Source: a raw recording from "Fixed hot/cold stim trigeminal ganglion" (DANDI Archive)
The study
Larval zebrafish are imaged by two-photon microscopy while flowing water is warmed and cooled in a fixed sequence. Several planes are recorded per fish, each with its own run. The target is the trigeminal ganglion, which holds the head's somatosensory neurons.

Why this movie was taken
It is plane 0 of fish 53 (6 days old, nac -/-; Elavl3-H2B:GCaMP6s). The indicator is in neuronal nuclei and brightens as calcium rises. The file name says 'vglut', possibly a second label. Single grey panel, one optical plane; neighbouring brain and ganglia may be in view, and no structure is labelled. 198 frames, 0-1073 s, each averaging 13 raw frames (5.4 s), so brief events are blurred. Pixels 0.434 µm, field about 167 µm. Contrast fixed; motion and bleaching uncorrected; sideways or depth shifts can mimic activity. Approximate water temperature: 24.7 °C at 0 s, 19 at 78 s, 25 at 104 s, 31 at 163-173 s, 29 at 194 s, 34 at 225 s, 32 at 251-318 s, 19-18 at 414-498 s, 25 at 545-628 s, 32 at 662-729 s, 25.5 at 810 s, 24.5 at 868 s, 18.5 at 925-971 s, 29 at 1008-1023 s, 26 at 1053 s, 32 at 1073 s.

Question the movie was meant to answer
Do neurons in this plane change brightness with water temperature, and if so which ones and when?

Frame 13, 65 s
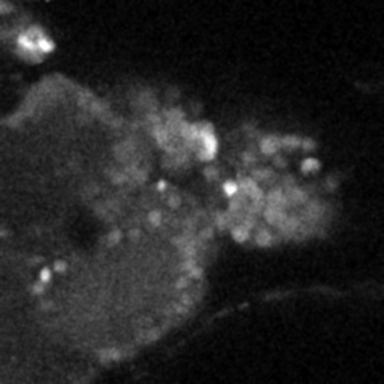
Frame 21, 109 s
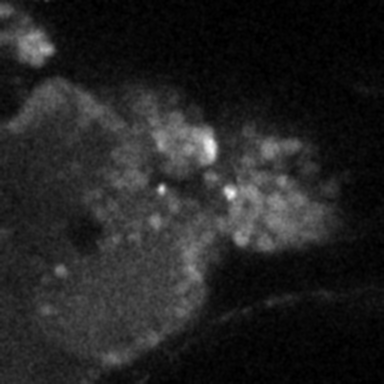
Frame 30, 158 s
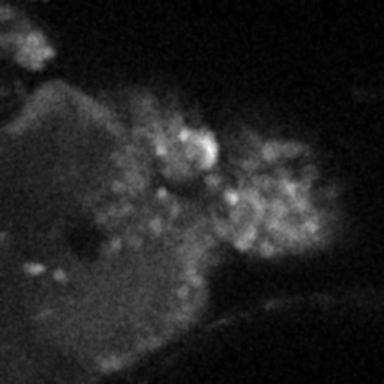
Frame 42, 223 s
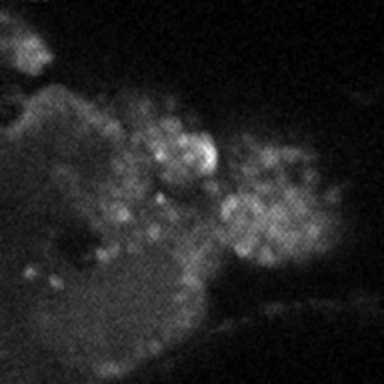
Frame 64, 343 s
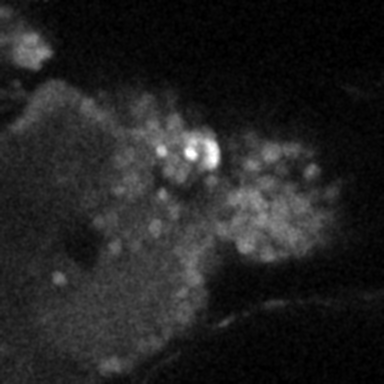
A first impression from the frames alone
Two near-identical cooling steps recruit different neighbouring cold neurons. Frames: in the first fall (about 25 to 19 °C) the outer-edge neuron is bright at 60-87 s, while the site of its lower neighbour is dark. In the long fall from 32 °C both are bright (398-425 s). In the last fall (about 24.5 to 18.5 °C) the pattern reverses: the lower neighbour is strong at 915-948 s and the original cell is dim but still visible. Positions were matched by eye relative to the clump's brightest edge. Inference: start, end and rough duration of the first and last falls are similar, so neither a fixed threshold nor cooling rate explains the swap. One cell may stay adapted after firing at 763-877 s while the other is sensitised by the earlier deep cold, so the active set would carry thermal history. Caveat: the neighbour cannot be confirmed in plane at 65 s, because it is hard to see when silent.

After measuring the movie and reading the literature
Cold-neuron swap is confounded by focus drift
Two neighbouring neurons in a fish's probable trigeminal ganglion do swap brightness between two similar cooling steps, but the focus drifted in between, so only one cell's lost response can be read as neural, and that single case was not repeated in the other recordings.

The test this claim needs, knowing that both cells were in plane in the first and last falls, comes out against it for one cell. No identical step without the intervening history is available either.

At the outer edge of the probable trigeminal ganglion sit two nuclei 9.6 µm apart. In the first fall, 24 to 18.9 °C, upper cell A brightens about fourfold and the site of lower cell B barely changes. In the long fall from 32 °C both light up. In the last, 24.5 to 18.7 °C at almost the same rate, B is bright and A does not rise. At a matched 19.1-19.2 °C A is 0.60 then 0.18, B 0.14 then 0.88. The first reader saw this correctly: one pair of one, not sideways motion, not a fixed threshold.

The focus, however, moved. Texture in the quiet part of the lobe is stable for two minutes, changes between about 160 and 310 s, and then stays much more alike: fall 1 matches fall 4 at 0.68-0.77, fall 2 matches fall 4 at 0.94-0.95. The lobe also grows more like the fish's plane 2. B shows no nucleus early, so its silence in fall 1 cannot be told from absence. In fairness, B is also nearly invisible at rest later.

A is more informative. Its nucleus is visible in fall 4, it responded strongly in fall 2 at similar depth, and it was modestly active just before fall 4. Adaptation is the likeliest reading, at about even odds. But it is one cell. Of 14 fall-1-preferring cells in four of five other movies, only four were focus-matched with a visible nucleus; none had A's full pattern. No other movie showed a strong compact B-like cell. The swap therefore repeats in 0 of 5.

One hint is less exposed to focus: at 24-25 °C, four of seven cells are at least 1.5 times brighter after cooling from 32 °C than after warming from 18 °C, with texture similarity 0.94. That suggests responses relative to recent warmth, but A and B move in the same direction, which argues against opposite history effects and does not support sensitisation by deep cold.

Averaging and resizing could not have made the swap; imaging one plane could have made B's half. Adaptation of cold receptors is well known (PMC4591370; PMC7153793), and some mouse cold fibres simply vary between repeats (PMC5492152). The record does not report the effect, and no source paper was found. What is seen is a swap and a focus drift; the cause of A's lost response is untested.

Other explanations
Rivals overlap, so probabilities do not sum to 1.
1. Depth shift explains both cells: about 0.3. For: fall 1 vs fall 4 texture 0.68-0.77; local ring around A 0.28 (also affected by active neighbours). Against: A is bright at both the fall 1 and fall 2 depths but silent at fall 4, similar to fall 2.
2. Thermal history acts oppositely on the two cells: about 0.12. For: B is at 0.37 at 24-25 °C after cooling from 32 °C, against 0.13 after warming from 18 °C. Against: A is raised in the same direction in the same epoch (0.23 vs 0.11), as are F and G; 4 of 7 cells rise at least 1.5-fold, so this is shared, not opposite; texture between these epochs is 0.94, so depth is an unlikely cause of this hint.
3. Run-down or habituation of A: about 0.25. For: resting level falls 0.148 to 0.094. Against: A rises again to 0.2 at 844-880 s; B, C, F stay strong.
4. Fixed threshold or rate alone: about 0.05; start, end and rate nearly equal.
5. Sideways motion: less than 0.05; survives registration and tracked maxima.

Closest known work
Nearest opened: PMC4591370 (passages), a model of mouse corneal cold terminals with TRPM8 desensitisation; same: response to cooling depends on adaptation level, with hysteresis; differs: model, mouse cornea, no neighbour swap.
PMC7153793 (opened in passages): review of TRPM8 adaptation; cites a mouse behaviour study (PMC4197096, not openable) in which paw withdrawal follows the difference from the adapted temperature.
PMC5492152 (opened in passages): mouse cold fibres; C-fibre responses reproducible, A-fibre responses often variable at 3-5 min intervals; this makes trial variability of one cell unremarkable.
PMC12151342 (opened in passages): zebrafish temperature behaviour; nothing on repeated cooling in the passages read.
PMC6618937 (not openable): title only, ambient temperature shifts TRPM8 threshold.
Left as new: one zebrafish ganglion cell losing its response to a similar cooling step, not replicated.

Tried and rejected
Registration failed once and gave no output once; the FFT version worked. The first detector missed A as fall-1-preferring because A moves about 6 px; recovered with local background. Diffuse fall-4 brightening in fish 53's other planes rejected by local background. Search for A and B in plane 2 at the matched offset: not found, with texture similarity up to 0.78.
Results against my earlier reading, added on recheck: most fall-1-preferring cells elsewhere are not focus-matched or have no visible nucleus, so I withdraw them as a replicate of A; A as well as B is raised before fall 4, so opposite set-point shifts are not supported.
Raw-data handling: averaging 13 frames (5.4 s), resizing and smoothing cannot create a 60-fold-longer swap but can hide brief events; clipping caps B and C in fall 2. The single-plane excerpt can produce B's half through focus drift.

